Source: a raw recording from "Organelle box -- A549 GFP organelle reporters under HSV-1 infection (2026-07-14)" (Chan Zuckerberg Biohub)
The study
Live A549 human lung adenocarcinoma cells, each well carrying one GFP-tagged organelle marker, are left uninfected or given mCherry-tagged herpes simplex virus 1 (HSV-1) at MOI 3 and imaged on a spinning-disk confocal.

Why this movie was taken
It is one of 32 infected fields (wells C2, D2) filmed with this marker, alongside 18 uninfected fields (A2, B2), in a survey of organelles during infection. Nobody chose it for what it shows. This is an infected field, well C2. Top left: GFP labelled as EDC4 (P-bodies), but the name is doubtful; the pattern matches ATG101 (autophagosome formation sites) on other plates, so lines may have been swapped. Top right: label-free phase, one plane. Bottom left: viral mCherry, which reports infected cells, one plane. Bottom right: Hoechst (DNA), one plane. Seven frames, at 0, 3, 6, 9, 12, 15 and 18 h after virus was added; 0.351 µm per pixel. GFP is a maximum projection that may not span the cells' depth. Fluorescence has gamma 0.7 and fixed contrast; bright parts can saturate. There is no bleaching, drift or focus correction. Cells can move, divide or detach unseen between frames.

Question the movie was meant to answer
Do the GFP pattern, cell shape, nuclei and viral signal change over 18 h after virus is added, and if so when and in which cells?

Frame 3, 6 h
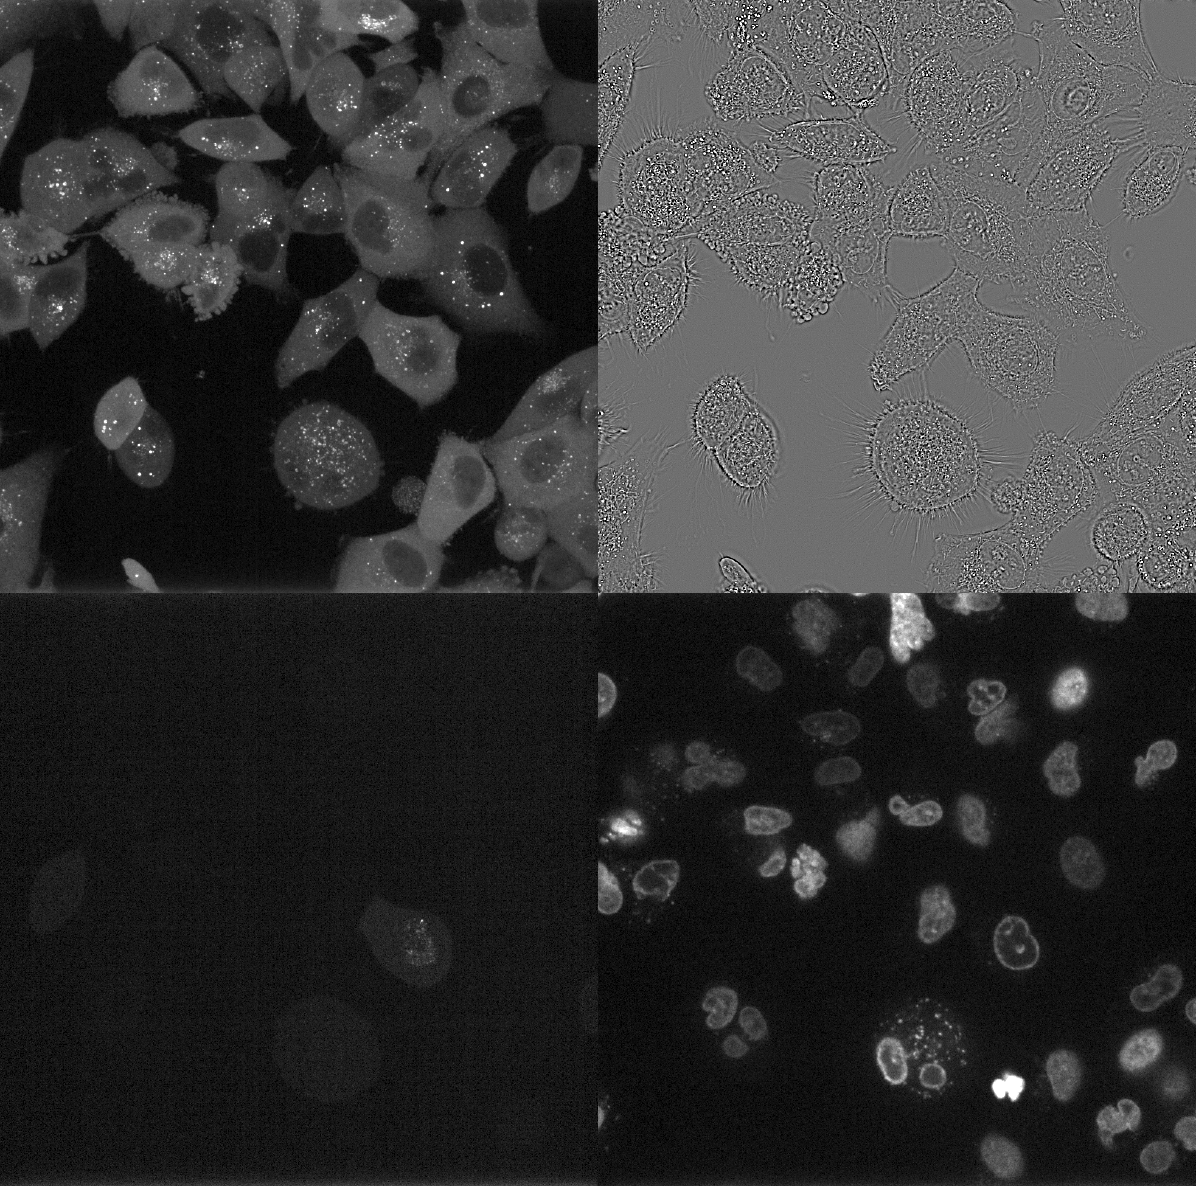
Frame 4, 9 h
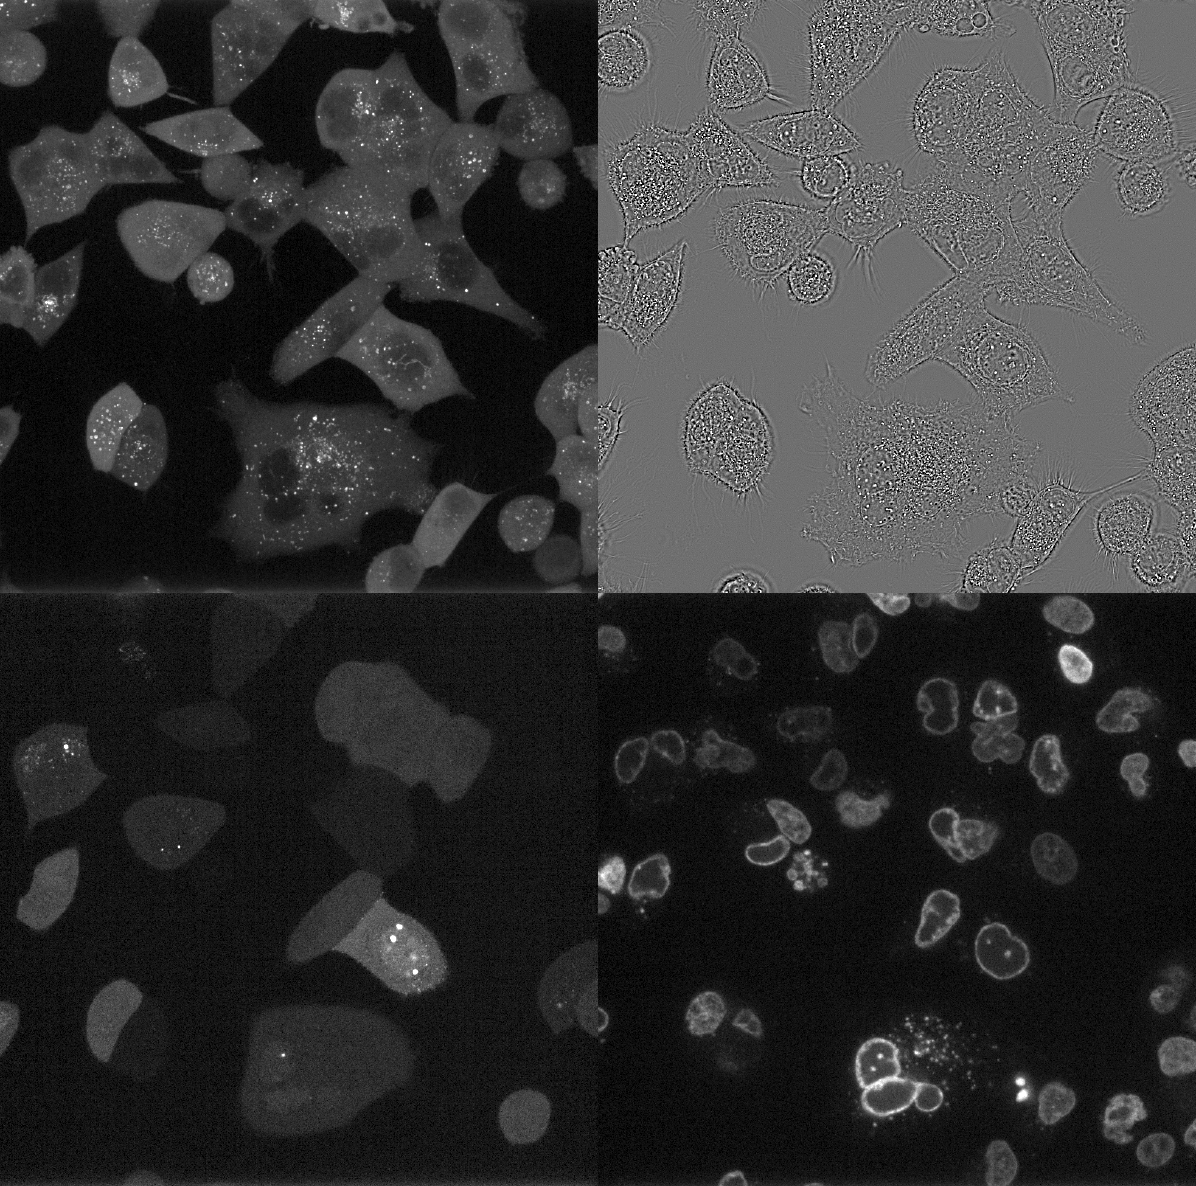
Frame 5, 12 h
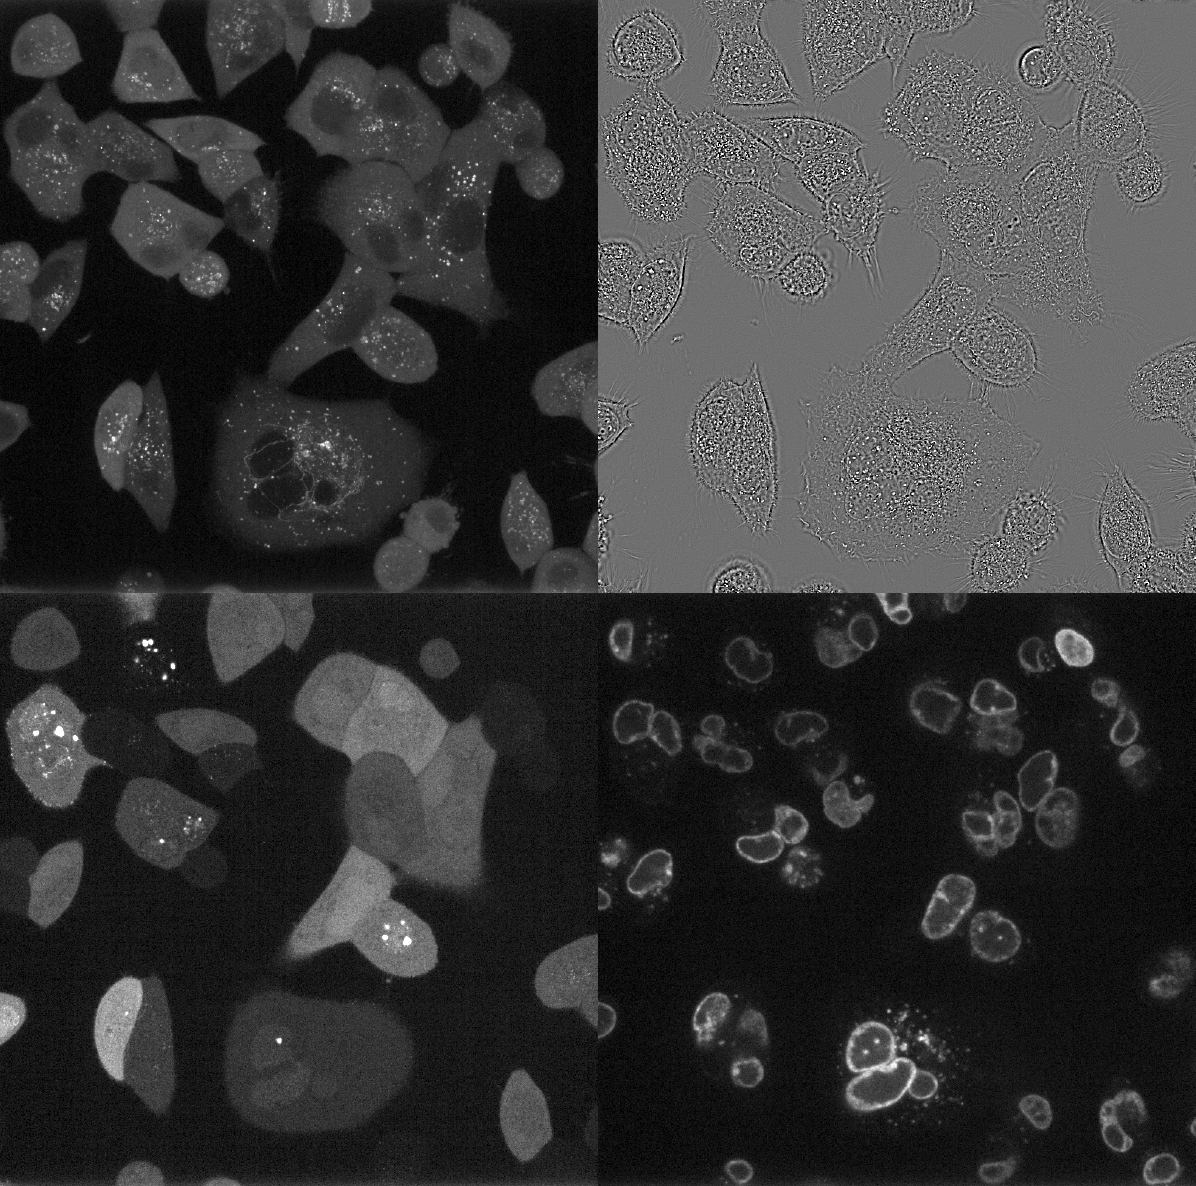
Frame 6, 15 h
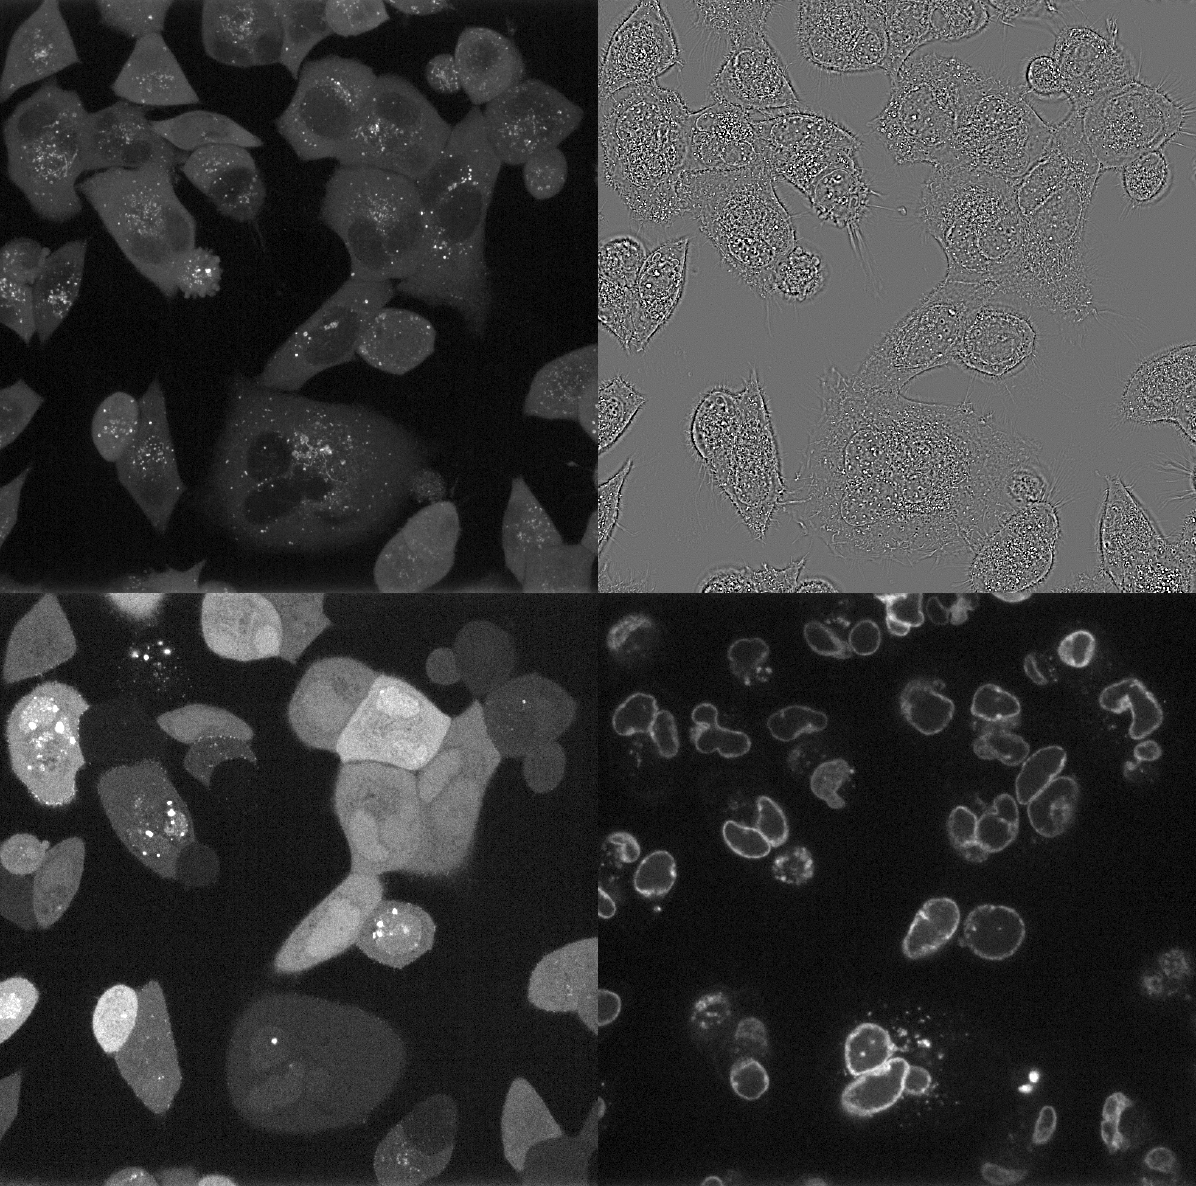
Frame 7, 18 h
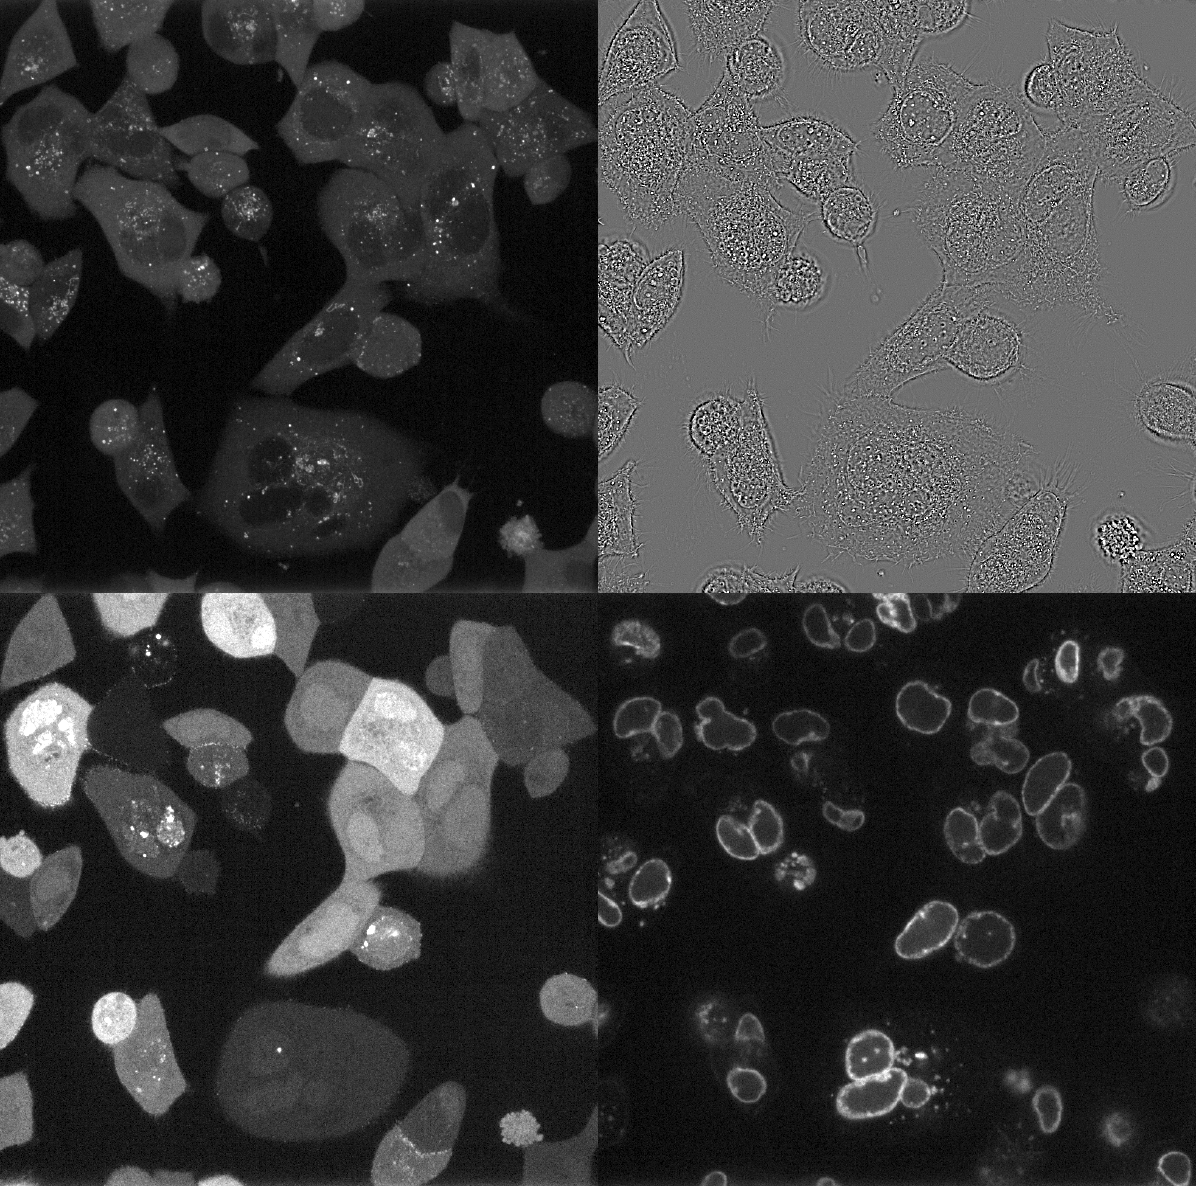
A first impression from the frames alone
Infected cells fall into two lasting mCherry classes: bright nuclear foci, or strong diffuse signal with no foci. Seen: from 9 h some cells hold foci over rim-stained nuclei. The central sheet and elongated cell reach equal or higher diffuse mCherry by 12-18 h, also with rimmed chromatin, but never form comparable foci. Touching cells can differ (polygonal and elongated), so position does not explain it. The earlier notes report the same pattern in two other infected fields. Known: a fluorescent tag on a capsid protein such as VP26 can cause nuclear aggregates (PMC3432071). Inference: the stock may mix viruses that carry intact tagged protein with viruses that express freed or altered mCherry. Alternatively, some cells may stall before capsid assembly. The tag is not stated, so the cause is open.

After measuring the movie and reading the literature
Infected cells show virus red as spots or haze
In four filmed fields of herpes-infected cells, 31 of 103 tracked nuclei showed bright red viral spots at some time, while many neighbours became as red or redder without visible spots in the one plane imaged; why they differ was not tested.

What could not be tested comes first. The tag is unstated, the stock was not examined, and mCherry is one plane every 3 h. The cause therefore stays open.

What is seen. In some infected A549 cells the viral red gathers into bright spots, often inside nuclei whose DNA lies at the rim; in others it spreads evenly. In the main movie the polygonal cell keeps foci from 6 to 18 h while the elongated cell touching it becomes brighter (0.51 against 0.35) with no excess spots, and the central sheet reaches 0.73 likewise. Across four infected fields in two wells, 31 of 103 nucleus tracks ever show foci, and none of 39 uninfected nuclei at 18 h does. At the last frame, 52 of 72 nuclei without foci are brighter than the median foci nucleus of their field.

How far it holds. Over the last 6 h, 49 of 52 foci-free nuclei stayed so and 10 of 12 kept their foci. But 3 of the 13 nuclei with foci at the end had gained them, spot contrast is continuous with 9 nuclei in between, and 7 of 25 foci calls are weak. About half the bright foci (84 of 169) lie in segmented nuclei. So 'two lasting classes of nuclear foci or none' is too clean. Some tracks share an ancestor, so counts are of nuclei, not independent cells.

What was compared. Diffuse level (p=0.25), time since onset (p=0.92) and chromatin margination (1.49 against 1.60, p=0.28) did not differ. That disfavours simple concentration-driven aggregation and early arrest. It does not identify a cause.

Two causes remain about equal. One fusion virus with cell-dependent assembly (42%) fits the diffuse signal present in 17 of 18 strong-foci nuclei and the conversions, but needs an unmeasured cell difference. A mixed stock (40%) fits the independence from diffuse level and the persistence, but only one strong-foci cell is nearly free of haze. The puncta test of particle release was inconsistent between fields (42 puncta) and supports neither.

Could the data form create it? One plane can hide foci above or below, haze near saturation masks them (far-left cell), and gamma display makes levels approximate. These affect individual calls, but sharp nuclei that stay smooth over several frames make them an unlikely sole cause. mCherry is not projected or averaged.

What is known. Tagged-VP26 HSV-1 gives nuclear foci in only some cells (PMC3432071), and punctate-nuclear and cell-filling red occur side by side in a planned two-virus PRV experiment (PMC3116869). What is left as new is modest: followed neighbours in a nominally single mCherry HSV-1 stock. Its use is a caution for reading mCherry in this archive as a simple infection marker.

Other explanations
(1) Mixed stock: one genome with fused mCherry, another with free or altered mCherry; about 40%. For: touching cells differ; diffuse level does not predict foci; 59 of 64 nuclei kept their class over 6 h; HSV-1 carrying homologous FP genes recombines and some VP26 fusions revert. Against: only 1 of 18 strong-foci nuclei is nearly foci-only, though a mixture should yield foci-only cells too; no gap in R; conversions occur; sources describe loss of colour or engineered cassettes, not this. The stock was never tested.
(2) One genome with variable release of free mCherry by proteolysis: about 9%. Gives foci plus haze; would need near-total release in some neighbours.
(3) Single-plane sampling or masking by haze: about 7% for the whole pattern, and certain for some cells (far-left). Against: sharp in-plane elongated and sheet nuclei stay foci-free over several frames.
(4) GFP bleed-through, autofluorescence or lysosomal mCherry: about 2%. Against: blank control, low GFP coincidence, foci inside rimmed nuclei. Some cytoplasmic spots could still be lysosomal.
(5) Smooth cells stalled early: disfavoured, because their margination is no weaker. A later block is part of the preferred explanation.

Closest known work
Nearest: PMC3432071 (opened, passages). Tagged-VP26 HSV-1; nuclei scored none/single/grainy/aggregated, changing with tag, cell type and time. Same: bright nuclear foci in only some cells. Left as new: touching cells followed over time, the smooth one becoming as bright or brighter. The tag there is known; here it is not.
PMC3116869 (opened): PRV with VP26-mRFP (punctate/nuclear) and a second PRV with cell-filling dTomato. Same two appearances from two genomes; differs in being deliberate, PRV, neurons.
PMC4664988 (opened): FP-VP26 aggregates; recombination between homologous FPs in HSV-1 gave unexpected nuclear signal in 24 of 200 mCerulean plaques. Differs: engineered Brainbow virus.
PMC5977239 (opened): some earlier VP26 fusions reverted to non-fluorescent. Differs: colour lost, not diffuse.
PMC11915863 (opened): free-mCherry and mCherry-VP26 HSV-1 used as separate viruses.
PMC5138200 (opened): estimates the number of HSV-1 genomes expressed per cell from three-colour mixtures.
PMC6570482, PMC10374626: not opened, only openings seen; single-cell HSV-1 variability.

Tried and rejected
Per-nucleus noise threshold missed far-left foci, so replaced by R. Diffuse level, onset and margination gave no difference; margination does separate infected from uninfected nuclei, so that measure can see a difference. Puncta in dark areas as a test of particle release: 42 puncta in all. Nearer to foci than to diffuse nuclei in 0.47 v 0.37 background, 0.65 v 0.35, 0.67 v 0.24, but 0.25 v 0.30 in D2_13; in the main movie puncta were closer to diffuse nuclei (5.6 um) than to foci nuclei (13.4 um). Inconclusive and not used as support. Concentration-driven aggregation alone, early arrest and bleed-through rejected as full explanations. Field overlap between C2_10 and C2_6 was not tested.

